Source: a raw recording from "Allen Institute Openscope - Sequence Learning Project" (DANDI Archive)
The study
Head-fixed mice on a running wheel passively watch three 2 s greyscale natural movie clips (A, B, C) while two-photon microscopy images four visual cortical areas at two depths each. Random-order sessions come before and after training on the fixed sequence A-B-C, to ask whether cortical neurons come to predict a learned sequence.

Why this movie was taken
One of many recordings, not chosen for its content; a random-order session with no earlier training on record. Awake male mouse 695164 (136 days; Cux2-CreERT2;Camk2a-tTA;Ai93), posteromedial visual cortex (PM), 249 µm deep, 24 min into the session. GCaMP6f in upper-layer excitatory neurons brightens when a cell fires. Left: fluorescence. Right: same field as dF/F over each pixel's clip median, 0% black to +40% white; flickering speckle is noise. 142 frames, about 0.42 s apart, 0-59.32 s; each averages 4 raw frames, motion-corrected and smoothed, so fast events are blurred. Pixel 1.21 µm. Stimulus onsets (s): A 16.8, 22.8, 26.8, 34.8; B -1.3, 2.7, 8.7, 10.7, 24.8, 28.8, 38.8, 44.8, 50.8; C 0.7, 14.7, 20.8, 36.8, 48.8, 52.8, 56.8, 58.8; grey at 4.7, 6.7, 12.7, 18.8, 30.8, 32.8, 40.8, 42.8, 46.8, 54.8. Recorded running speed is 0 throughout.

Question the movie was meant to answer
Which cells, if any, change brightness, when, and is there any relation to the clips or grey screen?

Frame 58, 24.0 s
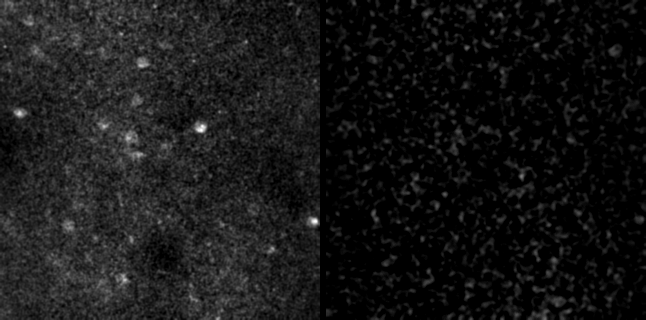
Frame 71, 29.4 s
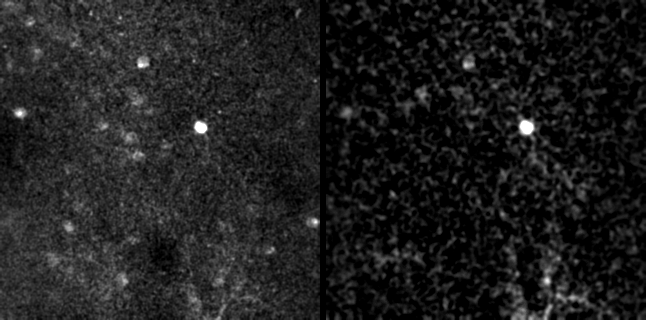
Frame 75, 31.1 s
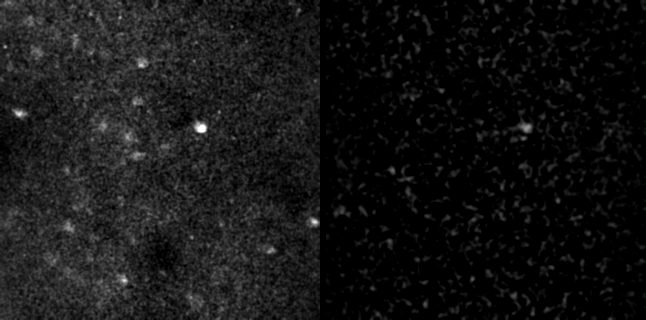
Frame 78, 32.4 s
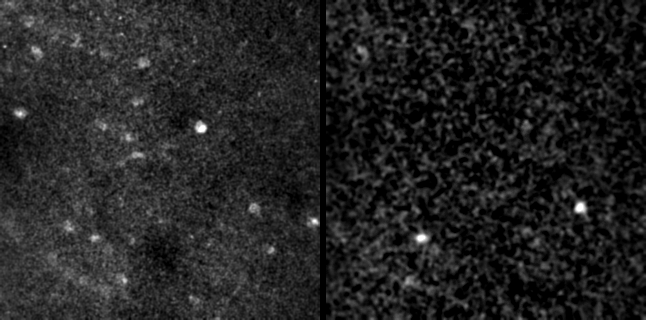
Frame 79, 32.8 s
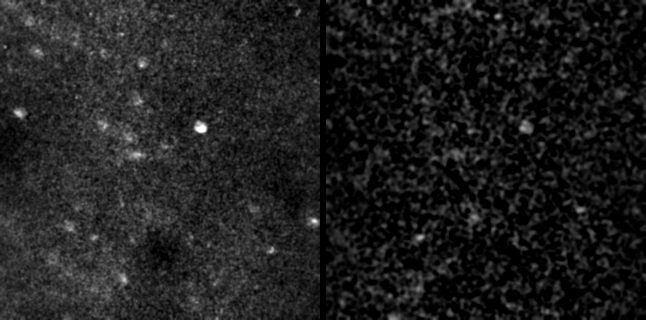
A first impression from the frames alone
The top-edge arbor may depend on the preceding clip: it fires at both C-to-A changes and at C-to-C, but not at the other A clips. Seen, with notes: the arbor lights at 17.7, 23.6, 49.6 and 58.9 s. Comparing these with the stimulus list, both A clips that followed C recruit it, the A after B (26.8 s) and the A after grey (34.8 s) do not, and the 58.9 s event sits at a C-to-C change. The exception is 49.6 s, in a C that followed grey. C-to-B changes do not recruit it in the notes. Inference: the response may depend on the transition or recent history rather than on one clip. This matters in a study of sequence prediction because the session precedes training, so any such preference would be a pre-existing baseline. Four events are far too few to establish it.

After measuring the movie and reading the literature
Dendrite flashes: too few to show clip memory
One nerve cell's branches light up as a whole four times in a minute, twice in both showings of clip A that followed clip C, but so few flashes could fall that way by luck, and two more flashes from the same branches eight days later do not settle it.

What cannot be shown comes first. The claim needs many C-to-A repeats, a fit of current clip, previous clip and their interaction over the session, and pupil data. This 59 s excerpt has two C-to-A changes; the later excerpt has none. The tests that could be run do not establish dependence on history.

What is seen: a branched arbor, probably one pyramidal cell, lights as a whole four times, at 17.67, 23.56, 49.64 and 58.90 s (z 26-60). Trunk, branches, corner process and cut body rise together while the field moves by no more than 0.2 px. Such global events are usual in mouse pyramidal tufts (PMC6974354); that the cell fired is inference.

The first reader's bookkeeping is right by nominal onset: C-to-A 2 of 2, other A clips 0 of 2, C-to-C 1 of 1, C-to-B 0 of 3, grey-to-C 1 of 4. Yet the 58.90 s event is stamped only 0.10 s after the change, so a small delay assigns it to the previous C, which followed grey.

For the idea: three of four after C gives p 0.011-0.043 by different nulls, and the chosen C-to-A/C-to-C grouping p 0.0005-0.009. The transition omnibus is borderline, p 0.031-0.057. Against: previous-clip omnibus p 0.067-0.082, or 0.29 after re-labelling; current clip does better, p 0.027-0.033. Some comparable pattern appears in 37% of random draws. Among 17 other active regions, not all independent, 3 reach p<0.05 for previous clip and 3 for transition.

The same arbor is found eight days later (correlation 0.87; other fields at most 0.31). It fires twice, at B-to-A and in grey after C; C-to-C gives nothing. Pooled, 4 of 6 events follow C (post-hoc p 0.008), but only 4 of 10 clips after C recruit it and some preceding clip reaches 4 of 6 in 19% of draws. That animal was running and trained, so it is no clean replicate.

Could processing make it? Averaging four raw frames does not create a branched arbor, but it blurs onset by up to 0.4 s, which matters for the last label. Excerpting can make the apparent preference: 568 of 39,974 raw frames are seen.

Best reading: sparse events with chance alignment, with stochastic clip-driven episodes (PMC8397750) as main rival. Nearest known result is previous-stimulus information in cat area 17 (PMC2785877). Only this arbor is claimed. Next: the full-session fit at about 10 Hz.

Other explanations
1) Unreliable drive by current clips A or C regardless of history (about 22%): the omnibus current-clip test is better than that for previous clip (p 0.027-0.033, checks, unchanged by re-labelling); 4 of 4 events in A or C (p 0.018, post hoc). Against: only 4 of 12 A/C clips recruit it; in the later movie 1 of 2 events is in grey; A and C are different films. 2) Real dependence on previous clip or transition (about 12%): C>A 2 of 2; pooled, 4 of 6 events follow C (post-hoc p 0.008; C>A/C>C p 0.003). Against: only 4 of 10 clips after C recruit it over both movies; some preceding clip reaches 4 of 6 in 19%; post-training events alone p 0.19; B>A recruits it once. 3) Arousal, pupil, or co-active network (about 5%, pupil not available): running is 0 here; the lower arbor is active at 23.56 s but also alone at 29.45 s; another region at (77,207) also lights in both C>A clips, which fits either shared drive or shared state. 4) Motion, focus or display artefact (<1%): shifts at most 0.2 px, left panel agrees, arbor re-found later.

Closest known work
Nearest opened: PMC2785877 (passages): cat area 17 responses to a letter carry about as much information about the preceding letter as the current one. Same: dependence on the previous stimulus without a learned sequence. Differs: lightly anaesthetised cat, spike ensembles, 100 ms letters, many trials. Left as new if real: one mouse PM arbor with 2 s films. PMC2860500 (opened, passages): areas 17/18 responses at transitions depend on the preceding image; not mouse dendrites or clips. PMC6974354 (opened, passages): mouse V1 L5 tuft events are global, sibling-branch r about 0.92; explains whole-arbor flashes; other layer and area. PMC8397750 (opened, passages): mouse V1 L2/3 movie responses are sparse, timed but stochastic episodes with gain changing over weeks; fits partial recruitment; no clip-order test in the passages read. PMC10860604 (opened, passages): Cux2 OpenScope V1 apical dendrites distinguish pattern violations on day 1; different design. PMC9981605, PMC10849505, PMC13496207 (abstracts only): expectation or timing in mouse visual cortex, not this measurement.

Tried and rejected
Motion, brightness and frame-jump artefacts: do not explain the arbor, though frame 141 is globally brighter (z 2.2) and frame 141-142 differences are above the median. Weak frames 52 and 109 (z 4.7, 3.2): no full arbor shape, though 109 has faint fragments near the trunk and cut body. Template in other fields: maximum 0.31 against 0.87 in the later movie. First single-pixel census was too noisy and was replaced by a stricter region census; that finds the arbor events on trunk points but misses two at a branch point, so it is only a rough control. In the later movie a weak rise at 10.1-10.5 s (mask z 5) comes mainly from the corner and trunk patches and a bright spot, not the distal branches; the arbor-wide event starts in frame 27, stamped 10.94 s, +0.14 s after A, so B before it may be the drive, and a neighbouring soma with crossing dendrites is also lit. Clips are treated as independent in all tests, which is rough at n = 4.

